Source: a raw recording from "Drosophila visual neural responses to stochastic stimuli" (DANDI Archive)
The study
The authors alter ion channel expression in single cell types of the fly motion-detection circuit and ask how the timing of inputs to the direction-selective T4 (light-edge) and T5 (dark-edge) cells relates to speed tuning.

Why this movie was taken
It is one of many recordings collected to compare T4/T5 responses between manipulated flies and genetic controls. By its label, this female is a control carrying the slo overexpression transgene with no target cell type. T4 and T5 in the optic lobe of the living fly express GCaMP6f (brighter when calcium rises), imaged by two-photon microscopy. The session used visual stimuli including random gratings; what was shown during this clip, and when, is not stored. Left: fluorescence, fixed contrast. Right: dF/F against each pixel's 25th percentile in the clip, -100% (black) to +670.9% (white). 195 frames, 0 to 59.69 s, about 0.31 s apart, each averaging 4 raw frames (first 780 of 12762); times assume 13 Hz, though a header says 3 Hz. Frames seem already motion-corrected; 187 raw frames shifted by over 8 px were moved back, so black margins and jumps can occur. Stripes or uniform flicker are probably stray stimulus light. Scale unknown; orientation may be rotated or mirrored.

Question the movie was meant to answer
Does T4/T5 calcium fluorescence change during this part of the session, and if so where and when?

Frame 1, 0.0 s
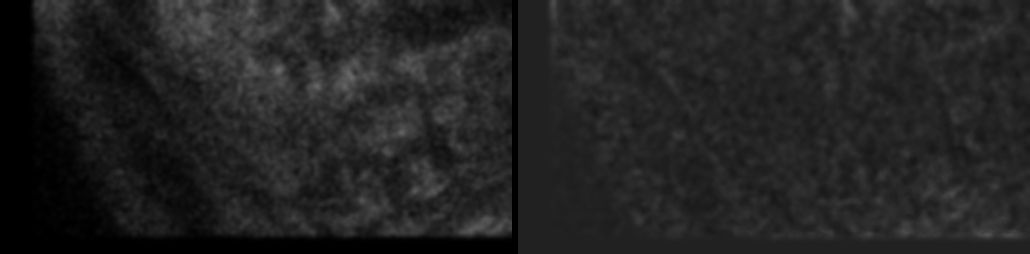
T4 and T5 are the first strongly direction-selective neurons in the fly's motion pathway. In other work, T4 dendrites in the innermost medulla compare light-edge inputs from neighbouring points in visual space, and T5 dendrites in the lobula do the same for dark edges. Both send axons to four lobula plate layers, each tuned to one of four directions. Differences in input timing let a cell respond when motion runs its preferred way, and should help set its favoured speed. Slo is a calcium-activated potassium channel that could alter that timing, but this control lacks a target cell type for the transgene, so the circuit should work normally. GCaMP6f will report calcium entering T4/T5 as they depolarise.

At present the population is close to its resting level: dF/F is low and nearly even across the tissue. The weak fluorescence is mostly resting indicator in a broad band of neuropil, bordered by a darker strip with fewer labelled processes. Patchy, rounded profiles on the other side could be clustered terminals or cell bodies; this frame cannot separate them. One small spot at the neuropil edge and a few nearby patches sit slightly above baseline, perhaps spontaneous activity, though noise or slight tissue movement could explain them.

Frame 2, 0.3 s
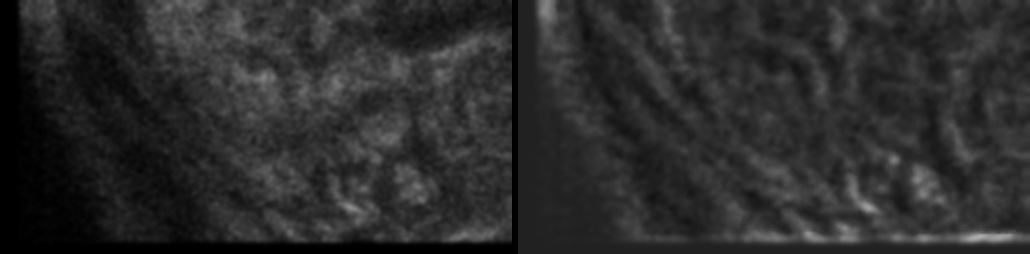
T4/T5 calcium probably rises modestly across much of the labelled tissue within 0.3 s of the start. Followed in the same structures, fluorescence stands about 60% above baseline in the rounded profiles and near the curved process, about 20% in the broad neuropil and only about 10% in the outer band. Stray light would add evenly, so it explains this poorly. A drive common to many cells is likelier, perhaps the display or laser switching on; other recordings in this dataset also brighten at their start.

The thin dF/F ridges with dark flanks are not calcium. The tissue and the edge of the scanned field shift together by about 2% of the field width, so these ridges come from image alignment and do not show that the brain moved.

The strongest local rises are in a curved process and a neighbouring rounded profile, which resolves into small bright spots. GCaMP6f can brighten this fast, so these may be terminals taking up calcium, although a small depth change could sharpen them too. A real response should now decay in the same structures.

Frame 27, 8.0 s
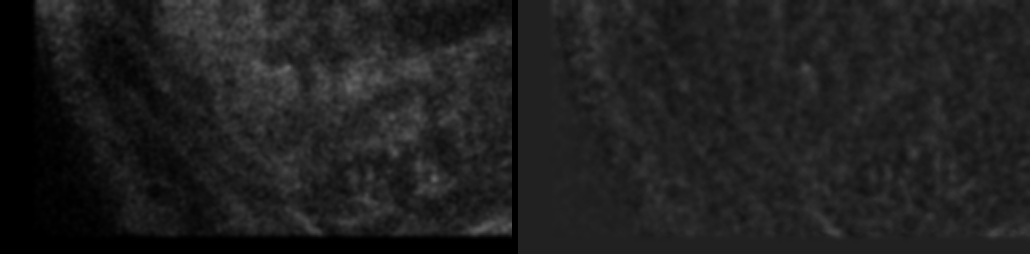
The T4/T5 population settles back to resting calcium over about 3 s, and no spreading response appears by 8.0 s. Signal in the rounded profiles falls from about 60–70% above baseline at 0.3–0.6 s to 30% by 1.5 s and 10–20% by 2.5–2.8 s. The profiles, neuropil columns and border strip stay recognisable and keep their places relative to one another, so falling calcium explains the fading better than lost focus. The decline is slower than GCaMP6f alone requires, so the drive probably tapered off. The profiles' small spots keep changing shape, perhaps as slight depth changes bring different neurites into focus.

One thin, oblique process at the neuropil's lower edge holds its calcium longer: it is about 60% above baseline by 0.6 s, still 50% up at 3.4 s, and then fades. It stays in the same place relative to the tissue, which argues against drift and favours continued or repeated calcium entry.

The quiet that follows suggests no effective motion stimulus, or responses too weak or brief to detect here.

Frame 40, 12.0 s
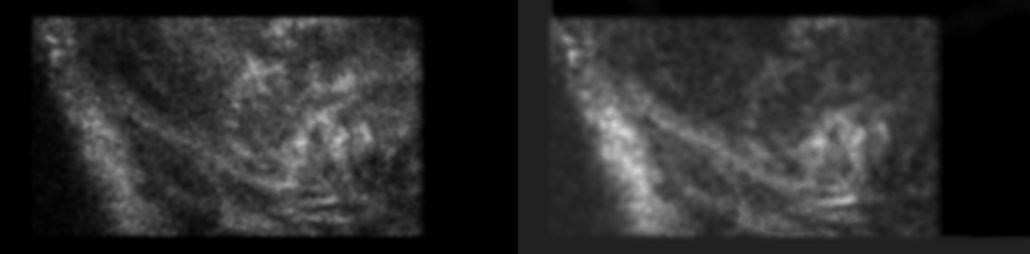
T4/T5 cells now respond strongly in two stages, the second a calcium wave that travels through two regions at once. From 8.3 s a curved process brightens, followed by the spotted profiles, the lower end of the outer band and, by 9.2–9.5 s, part of the neuropil's extension, while the main neuropil stays near rest. Most of this fades by 10.8 s.

At 10.8 s new activity begins at the neuropil's upper edge. By 11.4 s it has reached the neuropil's centre, and the upper end of the outer band flares to about four times its resting fluorescence. By 12.0 s the band's activity has run down to its lower end and processes near the profiles are bright. The image jumps in these frames and loses its margin, but the anatomy keeps its place, and the order of activation along the band cannot come from a shift.

A moving edge crossing visual space should recruit dendrites and axon terminals in parallel like this, because both maps are retinotopic. Which region holds T4 dendrites, T5 dendrites or terminals is not shown, and the stimulus is not stored.

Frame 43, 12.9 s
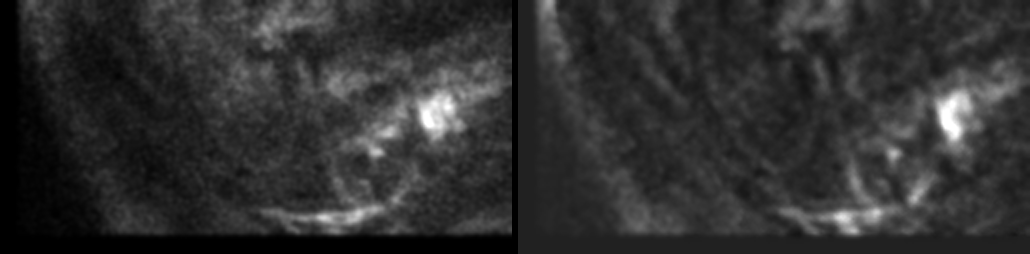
The calcium wave passes outward from the main neuropil into the T4/T5 processes beside the rounded profiles. At 12.3 s a compact patch there and the curved process are intensely bright, while the outer band is active mainly at its lower end. The band fades by 12.9 s, last at that end, so its dimming completes a wave that ran down from its upper end at 11.4 s. The patch stays strong through 12.9 s and the strip toward the field edge brightens beside it, as expected if neighbouring retinotopic columns are recruited in order. The curved process weakens only partly.

The band and the patch respond in parallel, so they are probably matched maps of the same visual space, though no single cell can be followed between them.

The patch's onset is uncertain because the 12.0 s image was cropped near its site, and the blur at 12.6 s probably comes from averaging raw frames that were aligned differently. Neither accounts for activity advancing through structures that hold their relative positions.

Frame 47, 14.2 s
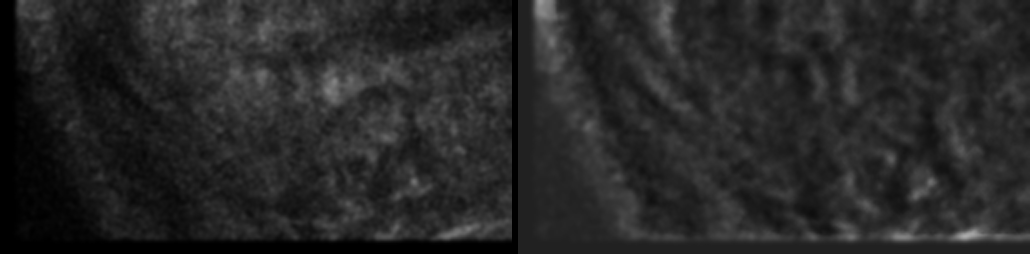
The outward T4/T5 wave reaches the field edge and leaves view, and the cells behind it return toward resting calcium. The compact patch loses much of its signal between 12.9 and 13.2 s while the adjoining strip stays strong. By 13.5 s the patch is faint and only the strip's far end, at the field edge, is bright; by 13.8 s that too has faded. Activity has thus passed from the neuropil's upper edge to the field edge in about 2.7 s. A moving edge crossing the retinotopic map would recruit cells in this order, although the stimulus is not stored and cells beyond the edge are unseen.

In other work, GCaMP6f can decay within a few tenths of a second, so falling calcium can explain the fading. The patch's doubled, blurred look at 13.2 s comes from averaging raw frames aligned differently, and says little about its size. The curved process fades over the same interval. The broad neuropil is near baseline by 14.2 s, apart from a small, weakly raised patch at its upper edge. The remaining faint ridges and bright bottom margin reflect image alignment.

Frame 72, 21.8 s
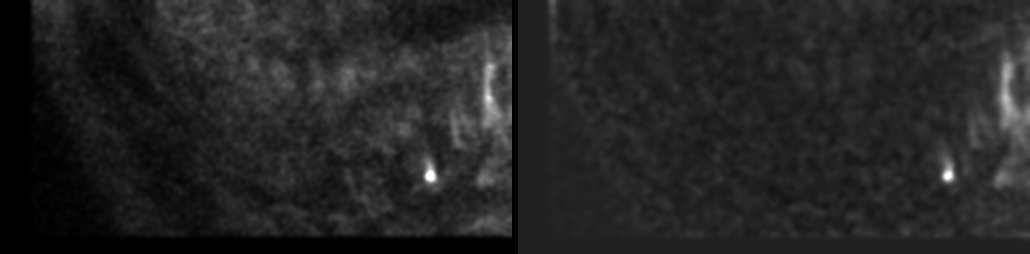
A small set of T4/T5 processes undergoes strong calcium entry after about 7 s near rest. Among the rounded profiles, one compact spot with a short tail becomes intensely bright, together with a long process and fainter neurites toward the field edge. Both are at baseline at 20.9 s and clearly active by 21.2 s, then keep climbing through 21.8 s. The broad neuropil is recognisable and near baseline, and the image holds still from 21.2 s, so movement is an unlikely cause. During the quiet period only a small patch at the neuropil's upper edge stayed weakly raised; the ridges of 16.6 and 20.6 s come from image alignment.

The spot is probably a swelling or terminal on a neurite, though a cell body is possible. Simultaneous brightening could mean several cells sharing an input, or compartments of one cell.

This onset follows the previous one, at 8.3 s, by about 13 s, again with the neuropil quiet at first. That fits a stimulus starting in a small part of the map, but spontaneous firing cannot be excluded from two bouts.

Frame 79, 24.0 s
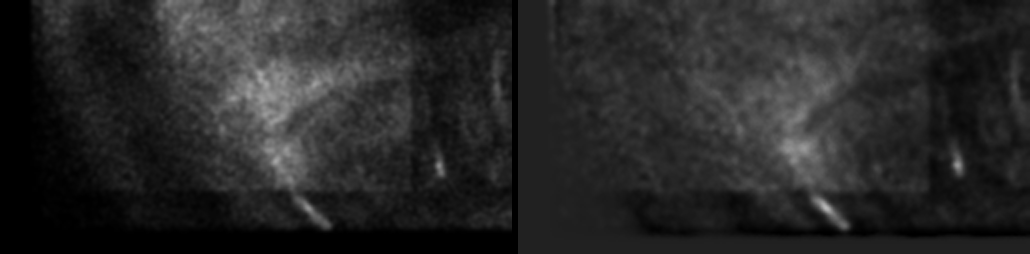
A broad group of T4/T5 compartments now responds, and the calcium signal sweeps across the main neuropil. The compact spot and edge process dip at 22.8 s and rebound at 23.1 s, just as activity begins at the neuropil's upper edge. By 23.4 s a cluster of short, column-like elements there is strongly active, together with a thin process along the border with the darker strip. By 23.7 s the strongest activity has moved to the neuropil's centre, and by 24.0 s it extends further toward the lower edge, where a second thin oblique process lights up beside the first. The surrounding anatomy holds its place, so calcium entry explains the sweep better than movement. Straight seams at 24.0 s show that differently aligned raw frames were averaged, so its exact breadth there is unreliable.

Neighbouring retinotopic columns firing in order is what a moving edge or bar would produce, though the stimulus is unknown. The direction matches the sweep of 10.8–13.5 s. This time the outer band stays almost silent, so a largely separate set of dendrites or terminals may be responding.

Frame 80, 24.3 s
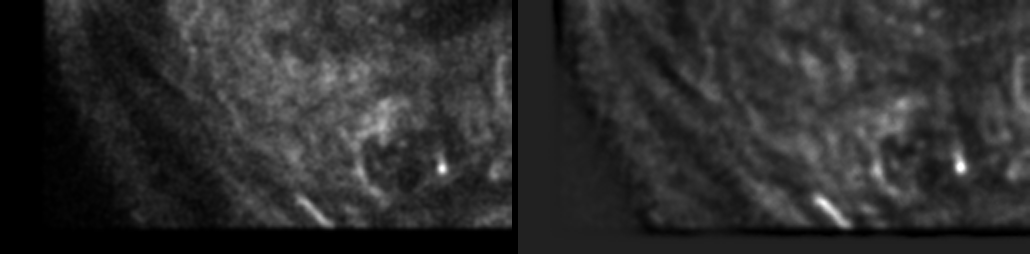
The T4/T5 wave leaves the neuropil's centre and reaches the processes around the rounded profiles. In the centre, fluorescence falls from about 170% above baseline at 23.7 s to 80% at 24.3 s, while the neuropil's inner extension and lower border are now raised. The curved process and a patch beside the profiles appear in the same step, about 100% and 70% above baseline. Their order continues the sweep from the upper edge, so they are probably the next retinotopic neighbours to be driven, although they were partly hidden by the seams at 24.0 s and their onset cannot be timed exactly. The fine ridges across the neuropil and border strip come from image alignment.

The oblique process at the lower edge stays bright and keeps its position from 24.0 s. The compact spot is still strong about 3 s after it appeared. Such persistence probably reflects continued or repeated calcium entry, since a single brief event should have decayed.

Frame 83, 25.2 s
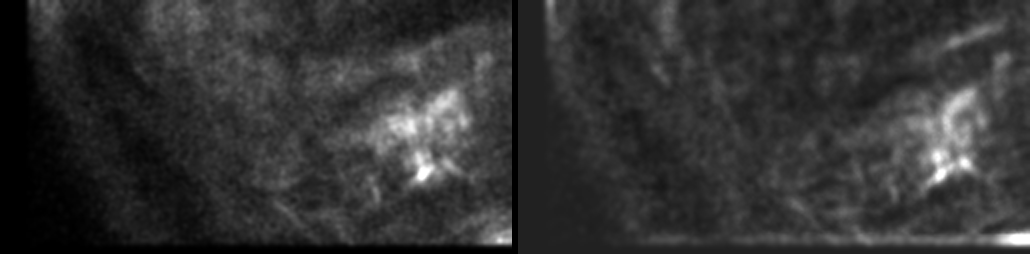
T4/T5 processes around the rounded profiles undergo strong calcium entry as the outward wave arrives there. Between 24.3 and 24.6 s the patch above the profiles jumps to bright spots, and another spot with a fine neurite lights up within the profiles, while the curved process and edge process hold their positions. Signal in the main neuropil is meanwhile decaying, so the strongest activity has moved on.

By 24.9 s activity spreads toward the cluster's far side, and by 25.2 s it covers small swellings joined by a short neurite and the tissue nearer the field edge, with the patch weaker. The tissue itself shifts by about 5% of the field height between 24.3 and 25.2 s, unlike in most frames, and some depth change is possible. Even so, the advance keeps its order when each structure is followed, so neighbouring cells recruited in turn are the likelier explanation. Some swellings may also clear calcium more slowly.

The original compact spot gives way to a dimmer hooked process before the swellings brighten, through falling calcium or lost focus.

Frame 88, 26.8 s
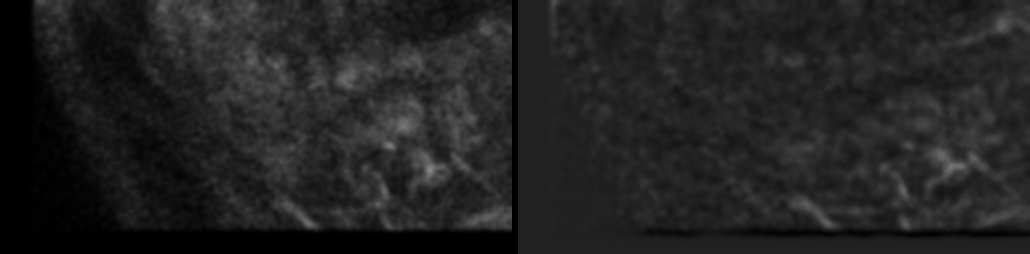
The T4/T5 cluster around the rounded profiles finishes its response as the outward wave passes toward the field edge. At 25.5 s activity is strongest in an upright process on the cluster's far side, the tissue at the field edge is at its peak, and the earlier patch has already lost half its signal. This order supports neighbouring cells being recruited in turn; the ridges across the outer band come from image alignment and do not change it. The wave has taken about 2.4 s from the neuropil's upper edge to here.

The far side and field edge then drop sharply between 25.5 and 25.8 s. The profiles and swellings stay recognisable in raw fluorescence and keep dimming through 26.8 s, so falling calcium probably explains the decline. Extrusion and buffering could clear it, with GCaMP6f setting the visible decay.

By 26.8 s a thin branched neurite between the swellings keeps a weak signal. The oblique process at the neuropil's lower edge fades more slowly than the cluster, still about 50% above baseline at 26.5 s, suggesting prolonged calcium entry there. The main neuropil is near baseline.

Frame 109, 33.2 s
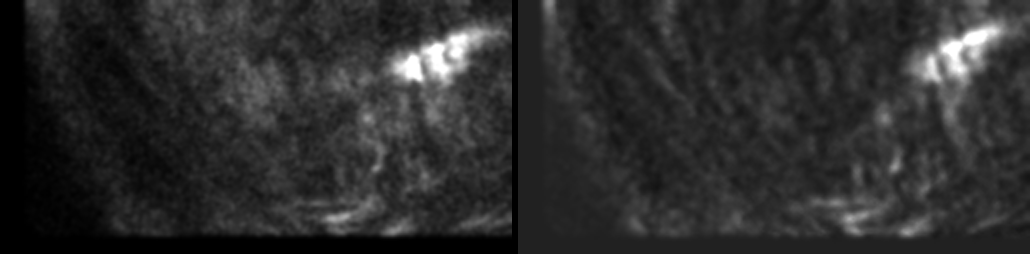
A compact T4/T5 group undergoes abrupt, strong calcium entry after about 5 s in which the population stays near rest. Until 32.0 s the swellings and far-side processes among the rounded profiles flicker weakly and fade, and the oblique process dims, so the earlier responses have essentially ended. Between 32.3 and 32.6 s segments at the field edge of the neuropil's extension light up; by 33.2 s a row of adjoining segments along the border with the dark tissue beyond it is active, its inner end further into the field.

The image shifts slightly, but tissue and field edge move together, and the same border lay dim in view for seconds beforehand, so this is calcium entry and not refocusing. The segments, separated by narrow dark gaps, are probably neighbouring retinotopic columns or terminals recruited in order. The onset comes about 11 s after the one at 21.2 s and 24 s after that at 8.3 s, which favours a repeating stimulus over spontaneous firing.

A fainter process descending toward the profiles could belong to the same cells. The curved process at the lower margin also brightens in its earlier place, so it is probably active too.

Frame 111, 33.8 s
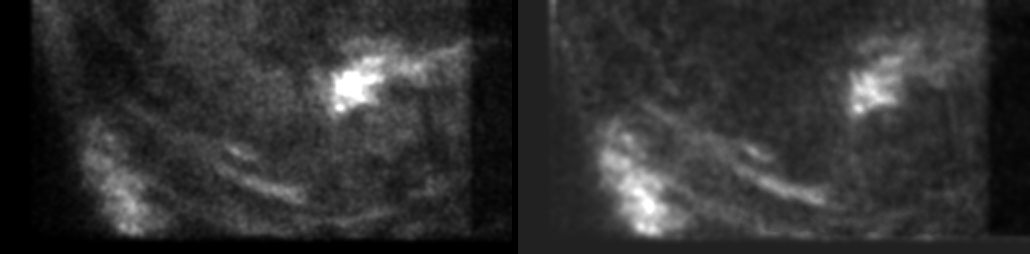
T4/T5 calcium activity passes inward from the field edge, in two regions at once. At 33.5 s the outer segments of the row weaken while a new group lights up beyond its inner end; by 33.8 s that group is very bright and the outer segments are faint but still recognisable. A rigid shift could not reverse which end is brighter.

The outer band joins in: its lower end flares at 33.5 s and the activity climbs along it by 33.8 s, reaching five to six times resting fluorescence. Long neurites between the band and the neuropil brighten one after another in step with it. The image shifts, but the band keeps its place, and no resting tissue in view is this bright, so calcium entry explains the signal. These neurites are probably axons linking matched retinotopic maps, though which cells form the band is not shown.

This sweep runs opposite to those of 10.8–13.5 and 23.1–25.5 s and takes another track: it favours the extension, whereas the outward sweeps were strongest in the patch beside the profiles. Separate tracks for opposite directions fit lobula plate layers, each tuned to one direction (PMC5582866).

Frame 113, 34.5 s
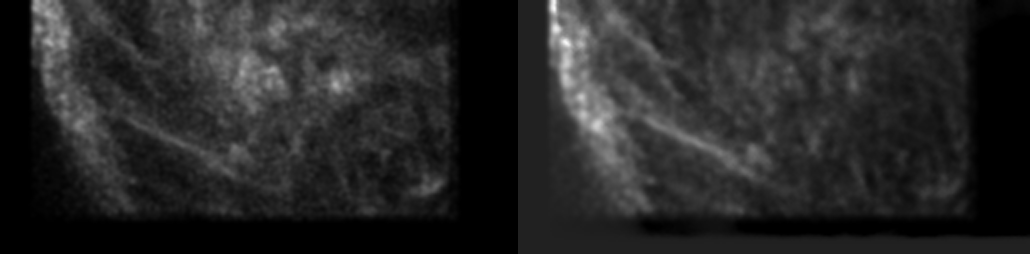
The inward T4/T5 wave moves past the segment row and into the main neuropil. By 34.2 s the row's inner group has shrunk to one bright spot with weaker neighbours, and by 34.5 s only a faint remnant is left, while moderate activity has spread to the neuropil's centre and upper parts, about 50% above baseline. The wave is weaker here than in the extension, but it continues in the same direction.

The outer band shows it most clearly. Its lower end dims while its middle peaks at 34.2 s, and by 34.5 s the activity is strongest in its upper half. A displaced strip of tissue would not pass its brightness along its own length like this, so these are successive cells taking up calcium.

A long, branched neurite running from the band's active part toward the neuropil peaks at 34.2 s, then dims in place. It lies higher than the neurites lit at 33.5–33.8 s and differs from the oblique process seen earlier at the lower edge. It probably belongs to cells joining band and neuropil, although continuity to a single cell is unproven.

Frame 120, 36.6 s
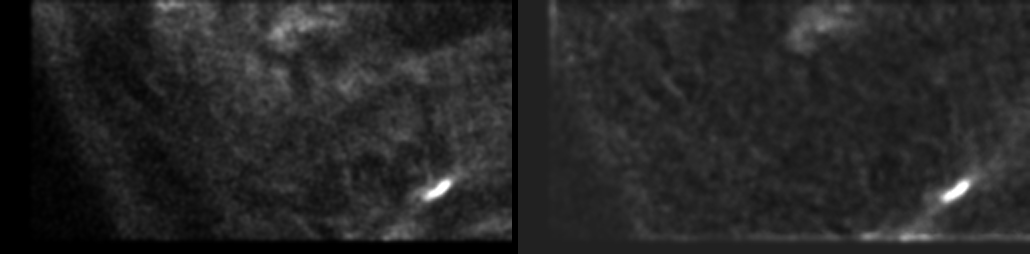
The inward T4/T5 wave finishes, and a few processes then become active on their own. At 34.8 s the outer band's upper end peaks at about four times its resting fluorescence and the neuropil's upper edge brightens with it; both stay high at 35.1 s and fade by 35.7 s. The wave has thus crossed the neuropil in about 2.5 s, and the band's lower-to-upper progress from 33.5 s ends here. This is the reverse of the order seen at 11–12 s, as expected if a stimulus moved the opposite way.

A spot beside the rounded profiles, a faint hook at 34.5 s, is bright by 35.4 s, dips at 36.0 s, then climbs to an intense level at 36.6 s with a neurite running from it toward the lower edge. The tissue holds its place from 35.4 s, so focus change is an unlikely cause. The dip and regrowth suggest renewed calcium entry into one cell or a few neighbours.

A separate patch at the neuropil's upper edge has been raised since the wave arrived at 34.5 s and rises a little further at 36.6 s, which could mean a shared stimulus or independent firing.

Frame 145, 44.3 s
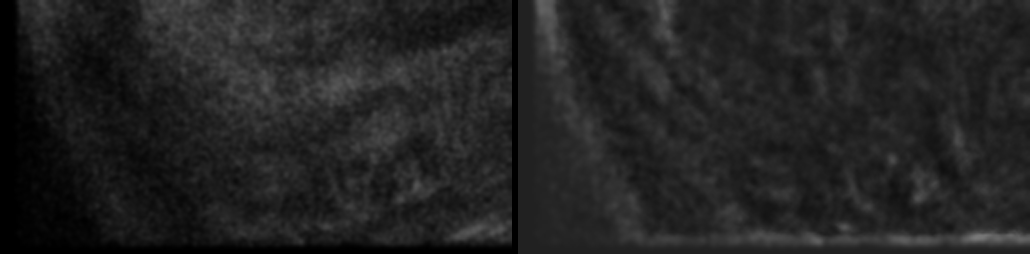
The small T4/T5 group beside the rounded profiles sustains its strong calcium signal, then falls toward rest, while neighbouring processes become active in three brief pulses. The intense spot and its neurite stay bright through 38.5 s in steady tissue, too long for one brief event, so calcium probably kept entering. The spot dims by 39.1 s and is near baseline at 40.6 s, when the profiles are still recognisable, so falling calcium is the better explanation.

An upright process and small swellings brighten at 38.5 s, before the spot has faded, and are near baseline by 39.7 s. They pulse again at 41.8 s and at 43.1–43.4 s, in the same places relative to the tissue. A patch at the neuropil's upper edge, raised since the earlier response, rises again with the second and third pulses. Distant sites brightening together suggest a shared drive more than chance firing. The doubled outlines at 38.8 s come from averaging raw frames aligned differently, and the ridges along the outer band likewise reflect alignment.

The main neuropil otherwise stays near rest, and by 44.3 s so do these processes.

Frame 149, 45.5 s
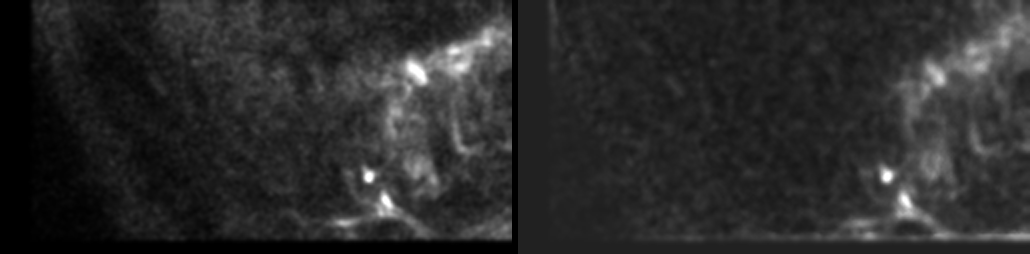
T4/T5 calcium activity again travels inward from the field edge as a coherent wave. Signal first appears at the outer end of the neuropil's extension at 44.6 s, in steady tissue. By 44.9 s that end and a hooked process below it are intensely active. By 45.2 s the signal reaches further along the extension, while the rounded profiles and a forked neurite at the lower edge brighten. By 45.5 s a segment at the extension's inner end and a compact spot beside the profiles are bright, while the outer end and the hooked process dim in place.

Calcium entry into successive cells explains this advance. The parallel progress through extension and profiles, with neurites between them, suggests matched dendritic and axonal compartments of retinotopic neighbours, probably driven by a moving edge, though the stimulus is unknown.

The wave starts 12.0 s after the inward wave of 32.6–35.1 s and follows the same track along the extension. The outer band, strongly active in that wave, is near rest here, so a partly different set of cells probably responds. Most of the main neuropil also remains near rest.

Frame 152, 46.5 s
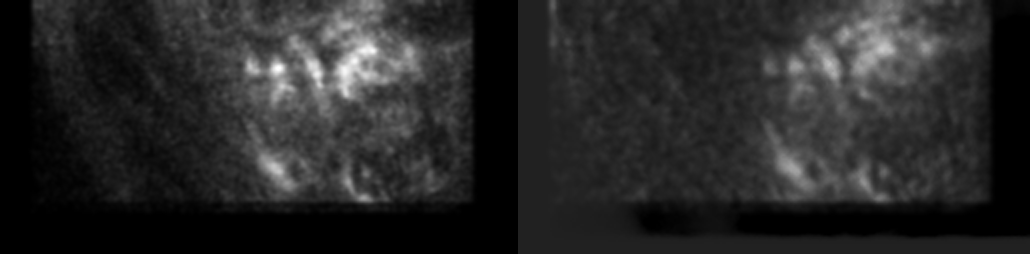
The inward T4/T5 wave continues past the extension and into the main neuropil, recruiting new cells while those behind it subside. Calcium signal is most intense at the extension's inner end at 45.8 s, as the outer arm dims in place, then spreads into a broad patch by 46.2 s beside a pair of faint column-like elements. By 46.5 s one of these elements has brightened near the same position, others are active deeper still, and the patch has faded to an arc. A parallel advance runs below: the compact spot fades by 46.2 s as a rounded patch further inward appears, which supports matched compartments of retinotopic neighbours. A moving edge remains the likeliest drive, though the stimulus is unknown.

The oblique process at the lower edge flares at 46.2 s, more than doubling its fluorescence in its usual place relative to the tissue, so calcium entry explains the flare. Its timing, as the wave passes above it, suggests that it serves the same retinotopic position. The margin jump at 46.5 s crops the lower edge, so its later course is hidden there.

The outer band still shows no strong response.

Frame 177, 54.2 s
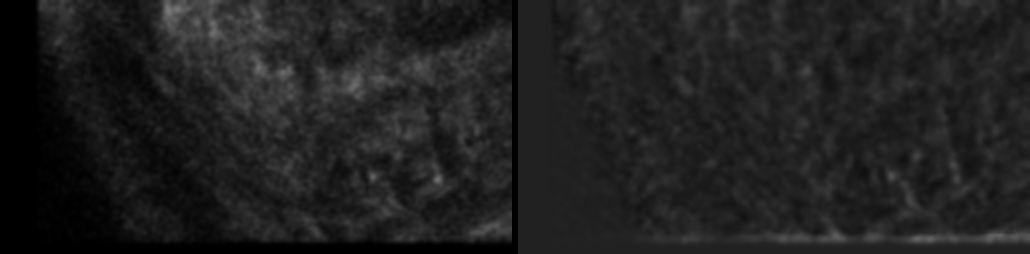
The T4/T5 wave reaches the neuropil's upper part and ends, and the population then declines slowly to near-resting calcium. At 46.8–47.1 s the strongest activity lies in column-like elements of the upper neuropil, with thin neurites bright at its lower border, so the wave has crossed the field in about 2.5 s. The neuropil is still about 30% above baseline at 47.7–48.6 s and near rest by 50 s. The columns and profiles stay recognisable, so falling calcium explains the drop.

Weak signals remain longest among the rounded profiles and in the oblique process, which is 60–70% up at 48.3–48.6 s and fades by about 52–53 s. It keeps its place in the tissue, so this is probably lingering calcium.

The clear bouts began at 8.3, 21.2, 32.6 and 44.6 s, roughly 12 s apart. The first two ended in outward waves and the next two were inward waves; the outer band joined strongly in the first and third only. Such order favours a repeating visual stimulus that varies in direction, and perhaps contrast, although its timing is not stored. If the pattern holds, another bout should begin near 56–57 s.

